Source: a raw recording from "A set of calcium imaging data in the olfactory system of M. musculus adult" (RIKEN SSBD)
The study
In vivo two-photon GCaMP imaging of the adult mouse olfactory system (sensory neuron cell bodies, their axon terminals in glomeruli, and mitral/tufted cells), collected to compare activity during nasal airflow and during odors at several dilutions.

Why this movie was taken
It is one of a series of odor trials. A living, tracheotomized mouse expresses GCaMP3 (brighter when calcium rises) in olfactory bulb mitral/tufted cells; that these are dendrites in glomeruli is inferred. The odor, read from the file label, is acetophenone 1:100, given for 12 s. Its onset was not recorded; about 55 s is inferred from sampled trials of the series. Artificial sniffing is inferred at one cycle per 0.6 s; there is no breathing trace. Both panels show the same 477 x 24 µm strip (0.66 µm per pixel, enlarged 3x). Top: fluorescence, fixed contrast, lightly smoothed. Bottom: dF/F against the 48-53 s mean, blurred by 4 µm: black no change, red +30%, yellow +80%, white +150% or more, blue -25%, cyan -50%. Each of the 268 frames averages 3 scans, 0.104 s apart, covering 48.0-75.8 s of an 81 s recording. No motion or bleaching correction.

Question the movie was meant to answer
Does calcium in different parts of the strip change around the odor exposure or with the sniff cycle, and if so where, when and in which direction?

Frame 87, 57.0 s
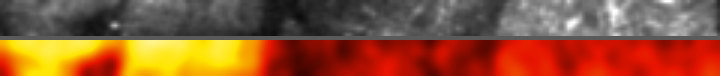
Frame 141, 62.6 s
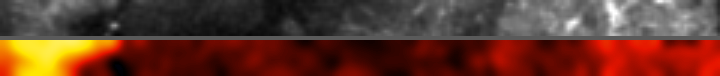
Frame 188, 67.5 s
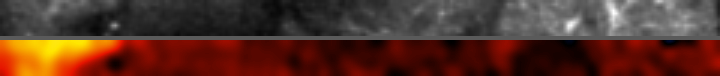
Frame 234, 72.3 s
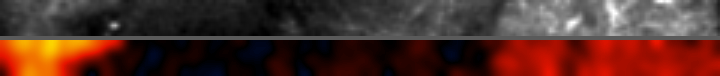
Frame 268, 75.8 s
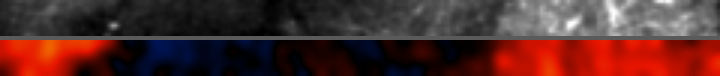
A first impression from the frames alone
The far end falls almost silent for about one sniff, then sniff-locked excitation restarts abruptly. The kymograph shows unbroken sniff-striped excitation from 55.8 s, one dark gap at about 67.8-68.5 s, then an immediate return to striped excitation that lasts to the end. From my notes, the core falls to 7-8% above baseline while the tufts keep pulsing, so airflow probably continued. A simple odor offset should give a monotonic decay. A fall and restart within about 0.6 s suggests either an offset-triggered burst of inhibition on terminals or dendrites, or a brief pulse of clean air at valve closure followed by residual odor. The pause recurs in three other trials (earlier analysis). That excludes chance but not a valve artefact.

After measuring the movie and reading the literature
One odor unit skips exactly one sniff
In four of four repeat trials at one site, a strongly odor-driven patch of a mouse's smell center skips exactly one sniff at about the time the odor should end and then resumes, while a sniff-following patch nearby keeps its rhythm; the cause was not tested.

What could not be tested comes first. There is no odor trace, valve record, nasal-flow record, sensory-terminal recording or receptor block, so the cause of this pause is unknown. Two checks that I could run went against a special inhibitory exchange between neighboring zones.

The pause itself is solid within its limits. In 4 of 4 trials of one field, odor and dilution, the far end of the strip pulses with every 0.6-s sniff for 20 pulses, skips one, and resumes on the next. The interval across the gap is 11.9-12.1 frames against 5.7-5.8. Drive on that sniff is the lowest of 31-32 in every trial, whatever decay constant is assumed, although its exact value depends on that constant. Twenty sniffs last 12 s, the stated exposure, so an odor-end event is very likely, but the valve time is inferred.

It is not an imaging fault: no duplicate frames, little saturation, no relevant movement, and 90-100% of the zone's pixels participate. Averaging three scans leaves nearly six frames per sniff and could not erase a pulse in one zone. Nor is it a missed sniff: the dense tufts keep a full-sized rise in 4 of 4 trials, though their mean level sags.

The neighbors are less clear than I first thought. The middle-left zone stands at its highest level of ten sniffs where the far end's peak is missing, 4 of 4, but in a later phase window it exceeds its usual drive in only 2 of 4. It also varies with, not against, the far end on earlier sniffs. The middle-right zone holds its peak level, but its rise falls by roughly a third to two-thirds, 4 of 4, and it has a small rhythm even before odor.

Falling input is therefore the simplest theme. A concentration step-down onto an adapted zone, which then recovers on residual odor, is slightly favored (0.42): the restart is graded in 4 of 4 trials, and the weak middle-right zone steps down without clearly recovering. A brief clean-air gap at valve closure is nearly as likely (0.40). An offset-triggered inhibitory burst, the first reader's lead idea, has little support: fluorescence falls at about its ordinary rate and stays above baseline.

The source paper was not reached. The nearest opened work, PMC6397952, shows mitral/tufted decrement responses near zero within a sniff; PMC13066794 shows offset suppression in glomeruli. What remains is the one-sniff skip with restart, a narrow new case of a known kind. A PID trace and blank-valve trials would decide it.

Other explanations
1. Delivery gap: about one sniff of clean air at valve closure, then residual odor. For: locked to 12 s in 4 of 4; drive simply absent; G3's rise halves on the same sniff, 4 of 4; G4 unaffected in pulse size. Against: G3 does not clearly recover when G1 does; G2's level is high in the gap and needs rebound or disinhibition. About 0.40.
2. Offset-triggered inhibition of G1, with exchange to neighbors (the first reader's first option). For: G2's level is highest at the missing G1 peak, 4 of 4; G2/G3 dips shrink. Against: G1 never goes below baseline; its fall is close to ordinary decay (-0.16 to -0.37 per frame, with noisy values to -0.53 near baseline; ordinary -0.16 to -0.29); G1 and G2 rise and fall together before the gap. About 0.08.
3. Concentration or pressure surge at valve switching that silences G1. For: G2's level rises. Against: G3's rise falls, G1 shows no extra pulse first, and G1 was not silenced at onset. About 0.06.
4. Lost airflow or a missed sniff. Against: G4's full-sized pulse in every cycle, 4 of 4. For: G4's net level sags on that sniff, 4 of 4, so a partial change of flow is not fully excluded. About 0.03.
5. Motion, focus, splice, saturation or display scaling: against, checks. About 0.01.

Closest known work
Nearest, opened: PMC6397952. Mitral/tufted cells in awake mice respond to sniff-to-sniff concentration changes, with firing near zero in some decrement responses; PID-monitored. Same: one-sniff-scale suppression after a presumed fall. Different: single-unit spikes, steps of 2-fold or less, two-sniff steps. Left as new: a single skipped pulse after 20 odor sniffs, with restart, in a glomerulus-sized zone, 4 of 4 trials at one site.
Other papers:
- PMC13066794 (opened): inverted OFF responses in mouse mitral/tufted glomeruli, including suppression of some glomeruli after offset; PID-verified. Different: persistent OFF states after 5-s odor; the passages read show no one-sniff gap.
- PMC8059884 (opened): mitral/tufted suppression nearly always matches reduced glutamate input, which argues against purely dendritic inhibition. No offset gap in the passages read.
- PMC3578271 (opened): juxtaglomerular OFF responses, duration-tested; no glomerular pause in the passages read.
- PMC7198493 (opened): depolarization silencing, mainly in OMP-null sensory neurons; bears only on rival 3.
- PMC4672005, PMC8127944 (not opened; openings seen): adaptation and concentration; plume dynamics.

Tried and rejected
- 'G3 keeps a full-sized pulse' and 'G3 has no pre-odor rhythm' (my first draft): both withdrawn after a check.
- Opposition between G1 and G2 sniff by sniff: not found; correlation is positive in 4 of 4 trials, nominally significant in 2.
- G2 increase as a general finding: holds in the G1-phase window only.
- Faster-than-passive calcium fall: not established; gap steps are similar to ordinary ones, a few larger near baseline where noise dominates.
- Suppression below baseline: absent.
- Missed sniff: G4 pulses in 4 of 4.
- Chance: G1's gap is the minimum of 31-32 sniffs in 4 of 4.
- Data processing: each frame averages 3 scans (0.104 s), giving about 5.8 frames per sniff, too fine to erase one pulse in one zone alone. The strip is a projection-free single plane. The 4-um blur and color scale affect only the bottom panel; I measured the gray panel. The excerpt covers both sides of the gap. Smoothing, clipping and detector offset can change percentages, not remove a pulse. Fixed phase windows and assumed tau do change drive values, as reported.

